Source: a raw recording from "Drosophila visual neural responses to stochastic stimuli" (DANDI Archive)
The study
The authors image motion-detection neurons in the optic lobe of living fruit flies during visual stimulation. They alter ion channel expression in single cell types to ask how the timing of excitatory and inhibitory inputs sets the speed tuning of direction-selective T4 (light-edge) and T5 (dark-edge) cells.

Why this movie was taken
It is one of many recordings collected to compare T4/T5 responses between manipulated and control flies; it was not chosen for what it shows. By its label, this female is a genetic control carrying the slowpoke (slo, potassium channel) overexpression transgene with no target cell type. T4 and T5 express GCaMP6f, brighter when calcium rises; two-photon imaging, 930 nm excitation. Left: fluorescence, fixed contrast. Right: dF/F against each pixel's 25th percentile in this clip, black -27.6% to white +629.2%, dim pixels damped. The clip covers 0 to 59.69 s, the first 780 of 12762 raw frames, 4 averaged per frame (about 0.31 s), so faster changes are blurred. Times assume 13 Hz; the series header says 3 Hz, taken as an error. The session included sine-wave gratings, but stimulus type and times in this clip are not stored. Horizontal stripes or uniform flicker are probably stray stimulus light. Stored frames appear motion-corrected, which can leave black margins and jumps; bleaching is uncorrected. Scale not recorded; orientation may be rotated or mirrored. No label identifies individual structures.

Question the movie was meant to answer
Does T4/T5 calcium signal change during this part of the session, and if so where, when and how strongly?

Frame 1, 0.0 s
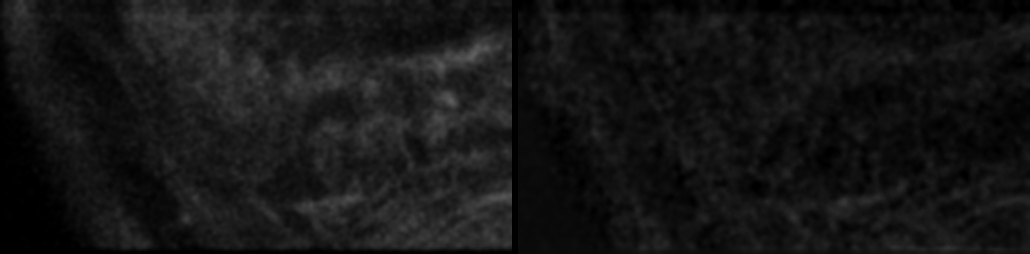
T4 and T5 neurons are near the bottom of their calcium range as the clip opens. These are the fly's first strongly direction-selective neurons. T4 dendrites in the deepest medulla layer compare inputs from neighbouring points in space to detect moving light edges, while T5 dendrites in the outer lobula do the same for dark edges. Both send axons to the lobula plate, where four layers each represent one direction of motion. From other work, excitation and inhibition arriving with different delays and at offset positions on the dendrite make a cell prefer one direction, and the timing of those inputs helps set which speeds drive it best. The study shifts that timing by changing channels such as slowpoke, a calcium-activated potassium channel. This control fly carries the transgene with no cell type to express it, so its responses should approximate the unmanipulated circuit.

GCaMP6f's resting fluorescence outlines banded, patchy neuropil, with the brightest strands probably being layers of T4/T5 processes or fibre bundles; nothing here identifies the layers. The dF/F is uniformly low, and the close-up region has no active spot, so no strong local response is under way. Whether a stimulus is on is unknown.

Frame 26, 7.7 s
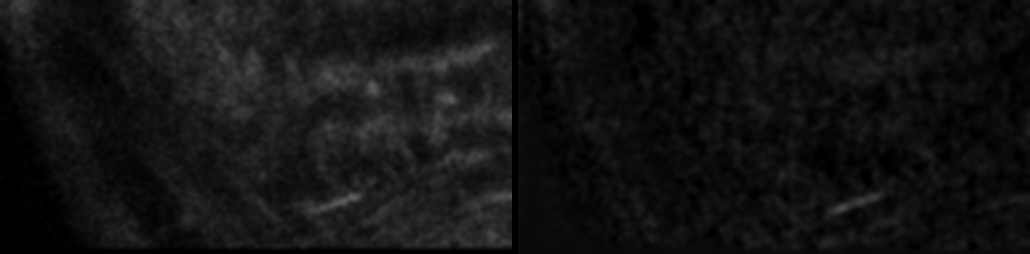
T4/T5 calcium probably rises briefly across most of the inner neuropil just after the clip opens, then settles to a low level. Average fluorescence climbs by about a quarter between 0 and 0.6 s, more in the inner neuropil and hardly at all in the broad band at its outer edge, and has mostly decayed by 2 s. A response to the display or laser switching on could do this, or the tail of an earlier stimulus; other flies recorded the same way show a similar but smaller rise.

After that the visible changes are confined to two thin strands. An obliquely running strand is bright by 0.6 to 1.2 s, fades, brightens again more weakly around 5.2 s and is faint by 6.5 s. By 7.7 s a neighbouring strand, lying at a steep angle to it, stands out instead. Both stay well below the top of the dF/F scale.

Calcium may be rising in small groups of T4/T5 axons or processes at different times. Slight tissue movement through the focal plane is at least as likely for the weaker changes: the second strand was already visible at 0 s, and thin fibres brighten sharply when they enter focus. No layer-wide response accompanies the later strand changes, so they are not clear evidence of a motion response.

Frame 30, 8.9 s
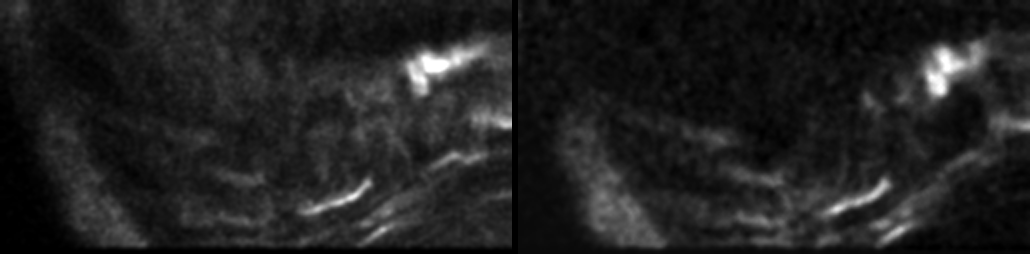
Calcium rises in several groups of T4/T5 processes within about a second, the first strong population response of the clip. It starts at 8.0 s in fibres beside the already visible strand and in neuropil where the lower of two inner strips leaves the field. By 8.3 s the lower stretch of the broad edge band, parallel strands between band and inner neuropil, and a knobby cluster in the upper strip join in. The cluster lags, then climbs to near the top of the dF/F scale by 8.9 s, while central neuropil stays close to rest.

A moving stimulus could do this by exciting cells with matching direction preference and receptive fields, leaving others quiet; the staggered onsets could reflect receptive-field order or input strength. In recordings from three other flies in this dataset calcium also begins to rise between about 8 and 10 s, which would be a coincidence for spontaneous activity and points to a timed stimulus.

The strand and cluster brighten in place, favouring calcium, although some fine texture fades as new fibres appear, so a focal shift may contribute. The 7.7 s strand keeps climbing without a break, so it was probably the leading part of this response.

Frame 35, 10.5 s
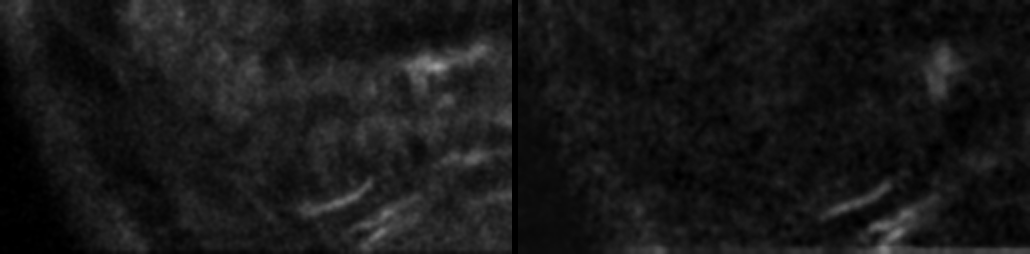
The T4/T5 processes return toward low calcium after about 2 s of activity, and the edge band shows that this was a weak travelling response. Calcium in the band peaks in its lower stretch at 9.2 s, halfway along at 9.5 s and at its upper end near 10.2 s, falling at each step from about +190% to +120% to +40%. A stimulus moving across neighbouring receptive fields, but driving them less well as it goes, would fit.

The knobby cluster peaks near 9.2 s at over +450%, stays high at 9.5 s, then falls steeply and is faint by 10.5 s. It fades in place over several tenths of a second, as expected if excitation stops, calcium is cleared and GCaMP6f unbinds it. The main oblique strand and the fibres beside it remain modestly raised, perhaps because they still receive input.

Central neuropil, within a few percent of rest at the height of the rise, brightens by up to about 50% at 9.5 to 9.8 s and then fades. It is probably a late, weak part of the same sequence; there is no clear sign of cells being pushed below baseline by inhibition.

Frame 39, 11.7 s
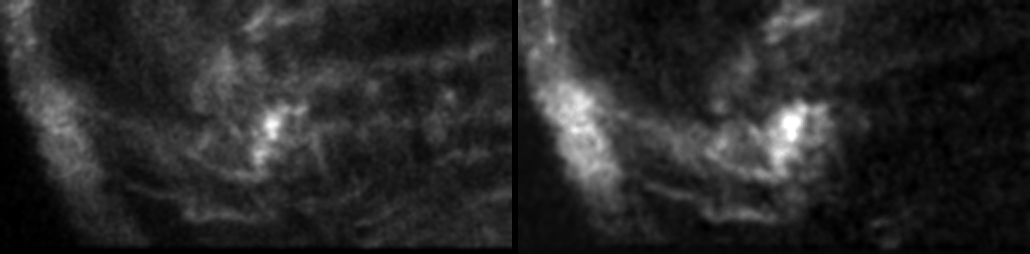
A wave of calcium now crosses the T4/T5 population, exciting neighbouring groups in sequence. Inner neuropil lights up at one end at 10.8 s, spreads inward at 11.1 s, forms an elongated cluster at 11.4 s, then reaches a more distant cluster near the top of the dF/F scale by 11.7 s, while earlier sites dim. The edge band follows the same order along its length from 11.4 s, opposite to the order in which it lit at 9 to 10 s, and fibres between the two are active by 11.7 s.

Neighbouring columns view neighbouring points in space, so a moving edge or grating bar entering this part of the visual field would drive such a sequence. The opposite order suggests motion in the opposite direction to the 8 to 10 s response. The paired fronts are probably T4 dendrites in the deepest medulla layer and T4 terminals in the lobula plate, which are joined by axons running through the chiasm between them [PMC6797552], though neither is labelled.

A focal shift is a weaker explanation, since resting strands elsewhere stay in place. A self-generated wave is also unlikely: two other controls and a manipulated fly show strong responses at 11 to 13 s of their own recordings. Meanwhile the oblique strands finish fading.

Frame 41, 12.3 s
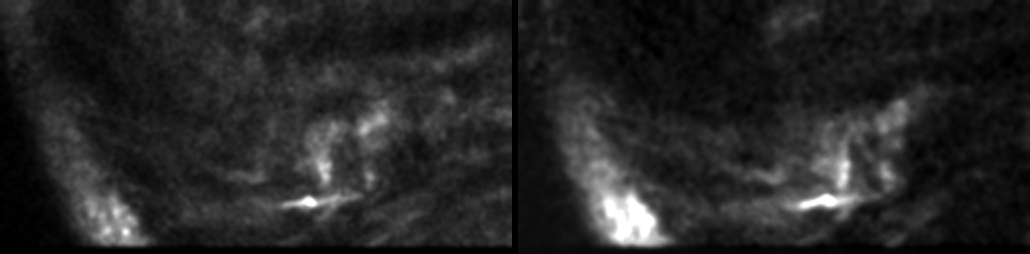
The calcium wave keeps travelling through T4/T5 columns, and the edge band and inner neuropil stay roughly in step. In the band, calcium is highest midway at 11.7 s and spreads toward the far end at 12.0 s. By 12.3 s it is concentrated in that end, reaching the top of the dF/F scale, while the earlier stretch dims. The inner front passes from the 11.7 s cluster to a neighbour, then to a more distant group, leaving partial activity behind.

Each site is strongly active for only a few tenths of a second, as expected if a moving edge or bar briefly drives each column. The matched progress strengthens the idea of two retinotopic levels sharing one stimulus, and argues further against a focal shift. The bright far end may reflect stronger input or lower resting signal.

A thin process below the inner clusters also brightens in place, most sharply at 12.3 s. It is probably an axon or small bundle, although a fibre entering focus could add to its signal.

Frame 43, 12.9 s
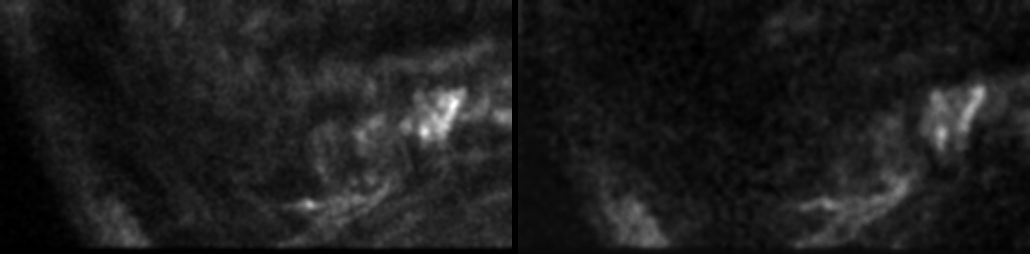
The calcium wave leaves the edge band but keeps moving through the inner T4/T5 neuropil. The band's far end falls from the top of the dF/F scale at 12.3 s to a weak signal by 12.9 s, while its earlier stretch is already near baseline at 12.6 s. The inner front reaches a more distant group at 12.6 s, starting on its near side, then extends to an adjacent elongated strand by 12.9 s as the groups behind it fade.

The fronts need not have separated: the band runs off the imaged field, so its next columns may be active out of view. The stepwise handover still fits an edge or bar crossing successive receptive fields, with the band's decline reflecting calcium clearance and GCaMP6f unbinding after drive ends.

The thin process below dims as neighbouring oblique fibres brighten. These are probably axons of the next columns, though a small focal shift could contribute.

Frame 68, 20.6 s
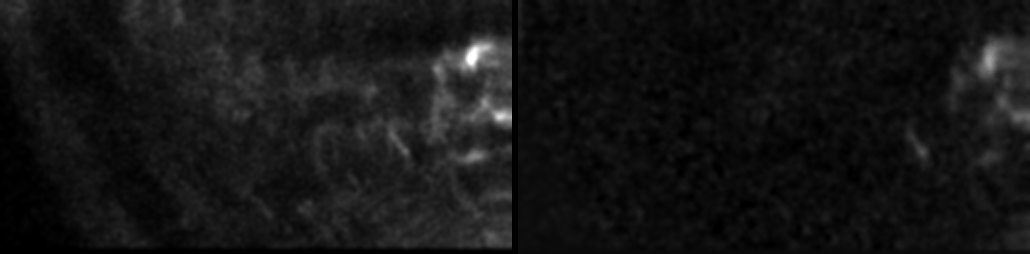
The T4/T5 population finishes its calcium wave, gives a short late response, rests for several seconds, then starts again at the inner neuropil's far end. The wave reaches the last visible inner group by 13.2 s and this group is fading by 13.8 s. Calcium then rises anew: an oblique bundle of fibres below the far end becomes strongly active at 14.2 to 14.8 s, and the same inner group recovers to about +80% at 14.8 s before both decline. Because they dip first, this looks like a second drive to far-end columns rather than the tail of the wave. Another control fly also has a separate burst at 14.2 to 15.4 s, in its own far-end terminals and fibres, so a timed stimulus event is likely.

From 16.6 to 19.4 s dF/F is low almost everywhere while resting strands stay in place, so the drive has probably stopped and cells have cleared their calcium.

At 20.3 s, 12.3 s after the onset at 8.0 s, clusters at the far end of the upper strip and a separate thin process begin to brighten, and by 20.6 s they stand out sharply with the edge band silent. Stable neighbouring texture favours calcium, although the thin process could be entering focus. One onset cannot show whether a wave will enter from this side.

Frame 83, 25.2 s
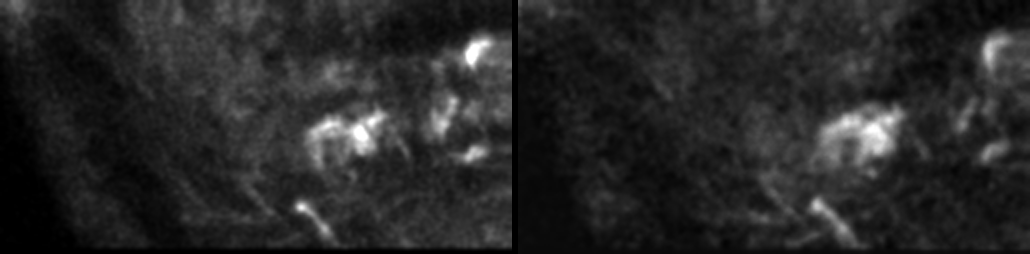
T4/T5 neurons at the far end of the upper strip stay active for over 4 s without passing the signal inward, so no sweep starts from this side. Their calcium peaks near 21.5 s, halves by 22.2 s, recovers by 23.7 s and is weaker by 25.2 s, while central neuropil stays silent until after 23.7 s. Repeated or sustained local drive could cause this; fine fibres reappear with the peaks alongside shifts at the image margin, so tissue movement may add to the fluctuation.

A separate calcium wave then starts. Faint processes brighten on the opposite side at 23.7 s, a wedge of neuropil follows at 24.0 to 24.3 s and moves inward with its oblique process by 24.6 s, and by 25.2 s activity has passed to an arched cluster in the lower strip, nearer the far end, and another process below it. The order and strip match the first wave, as expected for a similar motion crossing the same receptive fields, and three other flies respond near 24 s of their own recordings.

Unlike the first wave, this one leaves the edge band almost silent, at no more than about +50% along most of its length against +300 to +570% before, and uses steeper fibres below. T4 responds to light edges and T5 to dark edges [PMC5582866]. If the band holds T4 dendrites, the first wave was probably a light edge and this one a dark edge carried by T5, whose dendrites lie in the lobula.

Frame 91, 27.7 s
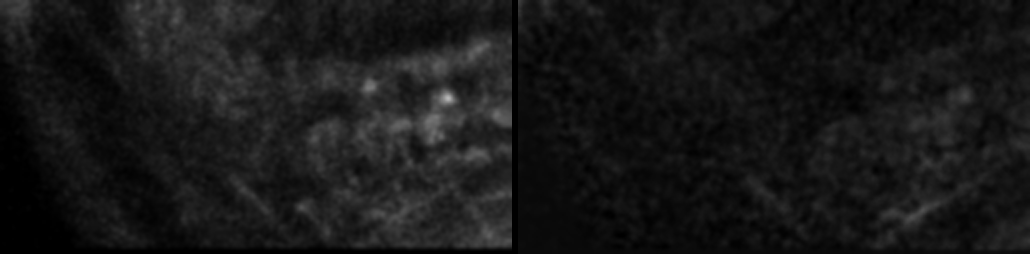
The second calcium wave finishes crossing the inner T4/T5 neuropil, and the population returns to near rest. Activity moves along the lower strip from the arched cluster into its neighbours by 25.5 s and reaches a far group with one bright spot by 26.2 s, while the process below dims. The crossing takes about 2 s, as in the first wave, and again calcium is several times higher in the lower strip than in the upper one. That supports the same direction and similar speed of motion over the same receptive fields. The edge band stays nearly quiet throughout, so the T4 dendrites it probably contains are not the source; a T5 response to a dark edge fits better.

The far-end cells of the upper strip, active since about 20.3 s, also go nearly quiet by 25.8 to 26.2 s. Because they stop as the wave arrives, a change of stimulus could explain both.

Calcium clearance probably causes most of the decline, but the far group loses most of its signal between 26.2 and 26.5 s, as strands hidden at 25.2 s regain their resting texture. A focal shift may therefore exaggerate the drop. A thin oblique fibre brightens weakly from 27.1 to 27.7 s, perhaps a late axon or one entering focus.

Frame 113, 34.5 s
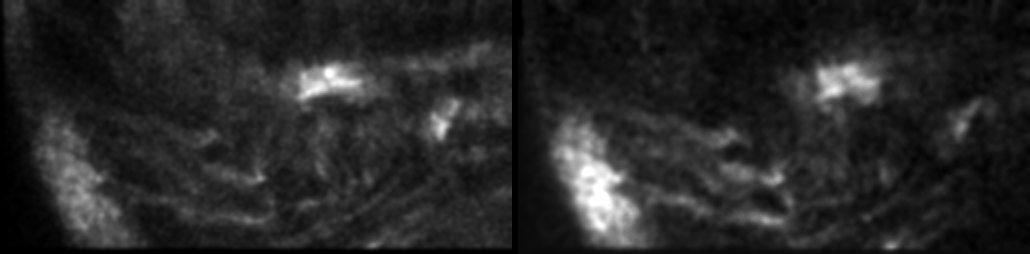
T4/T5 neurons rest with low calcium until about 32.3 s, then respond in the reverse spatial order to the two earlier waves. The onset at 32.6 s follows those at 8.0 and 20.3 s by the same 12.3 s step, as a fixed stimulus cycle would produce; three other flies also start responding near 33 s. By 33.2 s two parallel clusters at the inner neuropil's far end and the oblique fibres below them are active. By 34.5 s strong calcium in the upper strip lies well inward, its far-end stretch has dimmed, and the lower cluster persists weakly near its starting place.

An edge or bar moving opposite to the earlier ones would cause this. Both forward waves ran mainly along the lower strip, and this one runs along the upper strip while the middle of the lower strip stays low. In the lobula plate, adjacent layers 1 and 2, and 3 and 4, take T4/T5 axons with opposite direction preferences [PMC5582866], so the strips are probably two such layers.

The edge band, silent at 33.2 s, is near the top of the dF/F scale at 34.5 s, along with fibres running from it toward the inner neuropil. That again fits T4 cells answering a light edge, with dendrites in the band. Upper-strip resting texture stays in place, arguing against focus alone.

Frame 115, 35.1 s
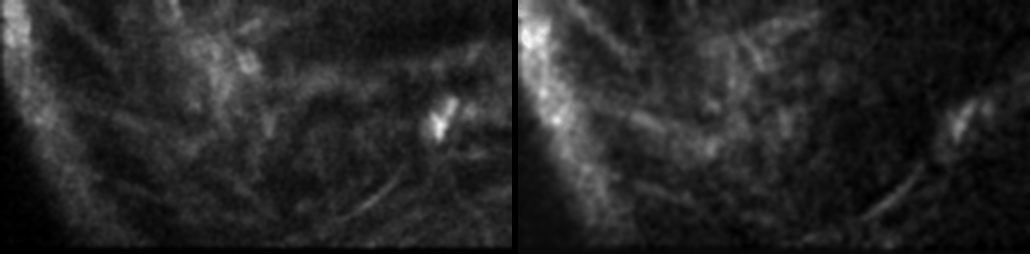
The reverse-order calcium wave keeps advancing through T4/T5 columns, and the edge band and inner neuropil again stay in step. Within 0.6 s the band's strongest signal slides from its lower stretch to the end running out of the field, fading behind; it crosses the visible band in about 1 s, as fast as the first wave did in the other direction. In the upper strip, the group active at 34.5 s dims by 34.8 s as calcium spreads further inward, then gives way to weaker, more diffuse activity beyond it.

The fibres between band and inner neuropil follow the same order: a thick one near the band's new peak brightens at 34.8 s, and another further along appears by 35.1 s as earlier ones dim. These are probably T4 axons linking matching columns of medulla and lobula plate, as expected if an edge or bar crosses successive receptive fields. Equal speeds in the two directions suit a stimulus repeated with its direction reversed.

The lower cluster barely changes, arguing against a field-wide focal shift. Its cells may be receiving continued local drive, perhaps with the thin curved process that brightens nearby.

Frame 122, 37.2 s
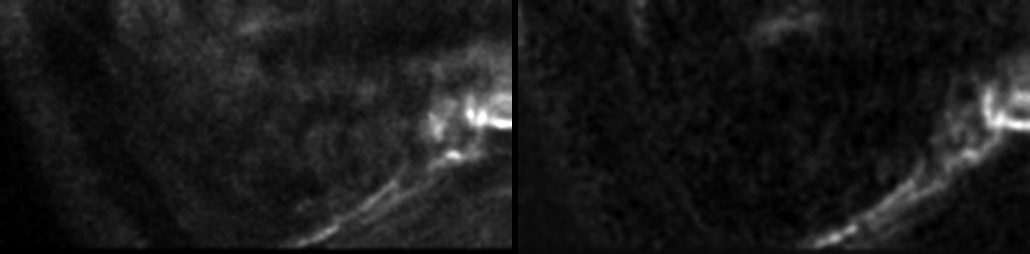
T4/T5 cells at the inner neuropil's far end strengthen their response while the reverse-order wave dies out elsewhere. The edge band and upper strip lose most of their calcium by 35.7 s and are near baseline by 36.3 s, consistent with drive ending and calcium being cleared. Activity in the lower cluster meanwhile extends outward to neighbouring processes at the field's margin, sags by 36.6 s, then nearly triples to more than +350% at 37.2 s.

The curved process below dims and recovers in step, becoming a bright multi-stranded bundle. This shared timing suggests axons belonging to the active far-end cells, though tissue movement could modulate both and bring extra strands into focus.

The late rise could be another edge or bar reaching these receptive fields, but no inward sweep follows. Like the activity from 20.3 to 25.2 s it fluctuates for seconds at the far end, but it lies in the lower strip rather than the upper one, so different cells, perhaps with another preferred direction, are involved. Two other controls show no clear burst at this moment, so a stimulus seen only by this fly's far-end columns, or spontaneous activity, are both possible.

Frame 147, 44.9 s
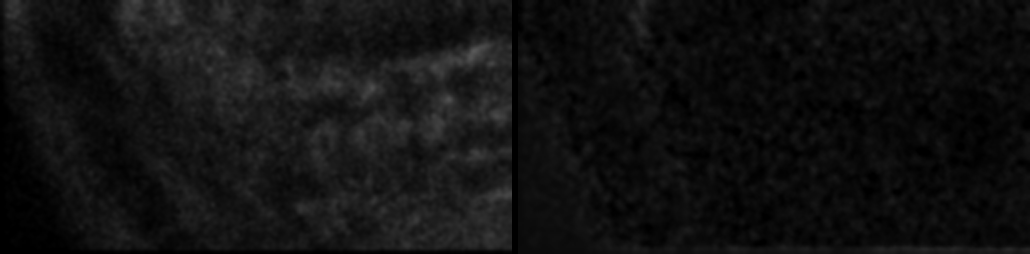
T4/T5 cells at the inner neuropil's far end end their prolonged response, and the imaged population settles back to low calcium. The far-end cluster and the bundle below it are still strongly active at 38.5 s, but by 39.7 s only a faint stretch of one process remains. Their joint decline supports axons belonging to the active cells, with drive stopping and calcium being cleared. Resting strands hidden or dim at 37.2 s reappear as the bundle vanishes, so a focal shift probably exaggerated both its brightness and its loss.

No inward wave follows, so another edge entering here is not supported. These lower-strip cells fall silent without a wave arriving, whereas the upper-strip cells stopped at about 26 s just as one did.

A small spot at the margin of the neuropil's opposite side flickers throughout this period, strongest near 41.2 to 42.2 s and weak by 43.7 s, without spreading. It lies where slight displacement moves tissue in and out of view, so it is poor evidence for a local response. The otherwise quiet field, now about 5 s long as in the gaps before 20 and 32 s, suits a pause between stimuli.

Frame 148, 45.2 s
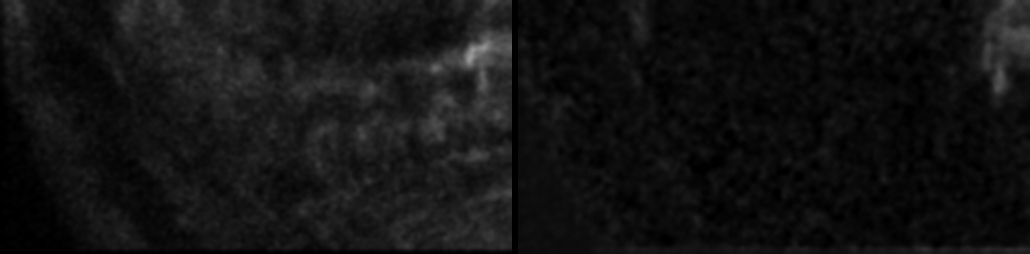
A local group of T4/T5 cells begins a new response, ending the quiet period. Within one averaged frame, about 0.3 s, calcium rises where the upper strip of inner neuropil leaves the imaged field. It involves the strip's brightest strand, diffuse neuropil beside it and two short processes running off it. Their dF/F is moderate, roughly a quarter to a third of the scale, so this could be the start of a rise or a weaker drive than in earlier waves.

The strand was already visible at 44.9 s and brightens in place, favouring calcium. The short processes are newly distinct, and fine texture changes slightly in the lower fibres, so tissue movement may add to the signal.

The onset falls 12.6 s after the one at 32.6 s, close to the 12.3 s spacing of the earlier onsets, so the same stimulus cycle probably drives it. The edge band and lower strip show no comparable rise, as if the edge or bar reaches only these receptive fields so far. A single onset cannot show whether a wave will follow, or in which direction.

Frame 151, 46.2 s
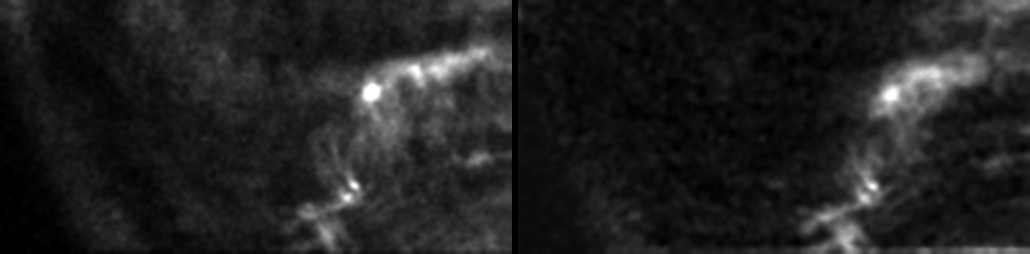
A calcium wave now runs through the T4/T5 columns of the upper strip, showing that the local rise at 45.2 s was its leading part. Neuropil at the field's margin becomes strongly active by 45.5 s. The signal spreads inward at 45.8 s, and by 46.2 s it peaks near the top of the dF/F scale at a spot further in, while the margin dims. The order and strip are those of the reverse-order wave near 34 s, as expected if an edge or bar again crosses these receptive fields in that direction.

The edge band remains nearly quiet, at most about +60% against almost +600% in the 34 s wave. As in the second forward wave, a response of T5 to a dark edge would explain that, because its dendrites lie in the lobula and not in the medulla layer the band probably represents. The lower strip's far-end strand barely changes and stays in place, arguing against a field-wide focal shift. Neuropil directly beneath the active stretch does rise, but much less than the upper strip, and crossing axons could account for part of it; the strips still look like layers with different direction preferences.

Below, two spots brighten abruptly at 45.8 s, followed by a branched process. Faint fibres reach from the strip toward them, so they are probably axons of the active columns, although strands entering focus could contribute.

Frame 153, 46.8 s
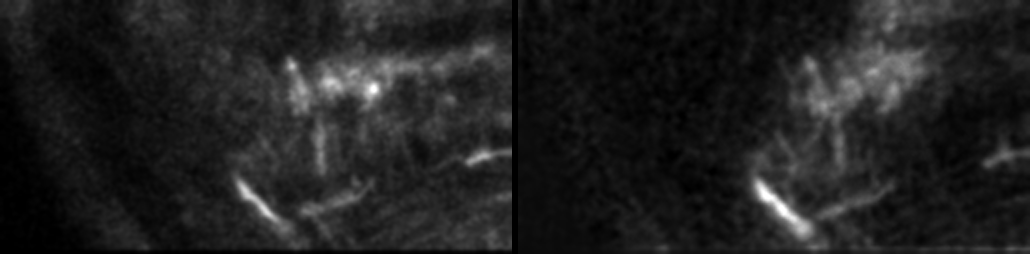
The calcium wave moves further inward through the upper strip's T4/T5 columns. The bright spot and the neuropil around it stay strongly active at 46.5 s while the margin keeps dimming. By 46.8 s both have dropped to moderate dF/F, and calcium has reached a new group on the inward side, with a straight fibre descending from it. This order fits drive passing from one set of receptive fields to the next.

The fibres below shift the same way: the two spots and branched process fade as an oblique process further along appears faintly at 46.5 s, then climbs near the top of the dF/F scale. It is probably an axon or bundle of the next columns, although its sharp appearance could partly reflect entry into focus. These steep fibres are not those that linked band and inner neuropil near 34 s. Axons between lobula and lobula plate run in separate sheets from the bundles that connect the medulla [PMC6797552], so they may belong to T5.

The lower strip's strand now brightens modestly in place, so the difference between the strips is one of strength rather than all or none. The edge band remains quiet.

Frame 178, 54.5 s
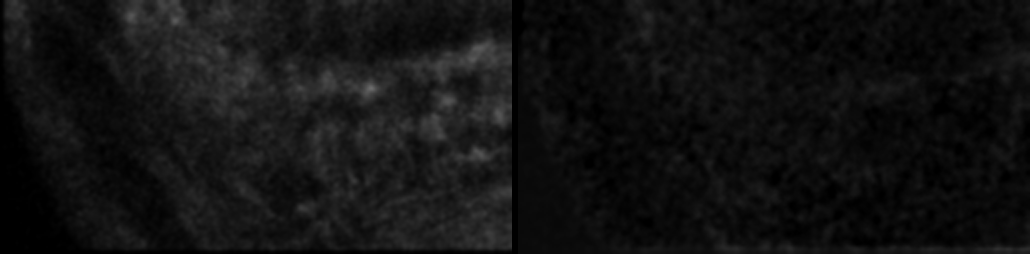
The T4/T5 population completes the reverse-order wave, responds again locally at the inner neuropil's far end, then returns to near rest. At 47.1 to 47.4 s calcium moves on through the inward end of the upper strip, and by 47.4 to 47.7 s it reaches bright clusters at the neuropil's opposite margin together with an oblique bundle beyond the earlier process. By 48.0 s most of the strip is almost at baseline, with some calcium left in that last bundle. The wave thus crosses the whole visible strip in just over 2 s, much as the one near 34 s did, but without the edge band.

From 49.5 s far-end spots at the margin become active with fibres reaching toward them; they peak near 50.5 s in the lower part, and by 52.0 s the strongest signal includes the upper strip's far end. No inward wave is seen. Repeated local drive is likely, since another control is also active near 50 s, but spontaneous activity is not excluded.

The oblique process bright at 46.8 s reactivates in the same place at 50.2 to 50.5 s, as it did alone near 1 s, so its assignment to the upper strip's next columns is doubtful. It fades with the far-end cells. Resting strands persist as dF/F falls by 53.2 s, favouring calcium clearance. By 54.5 s the field is quiet.

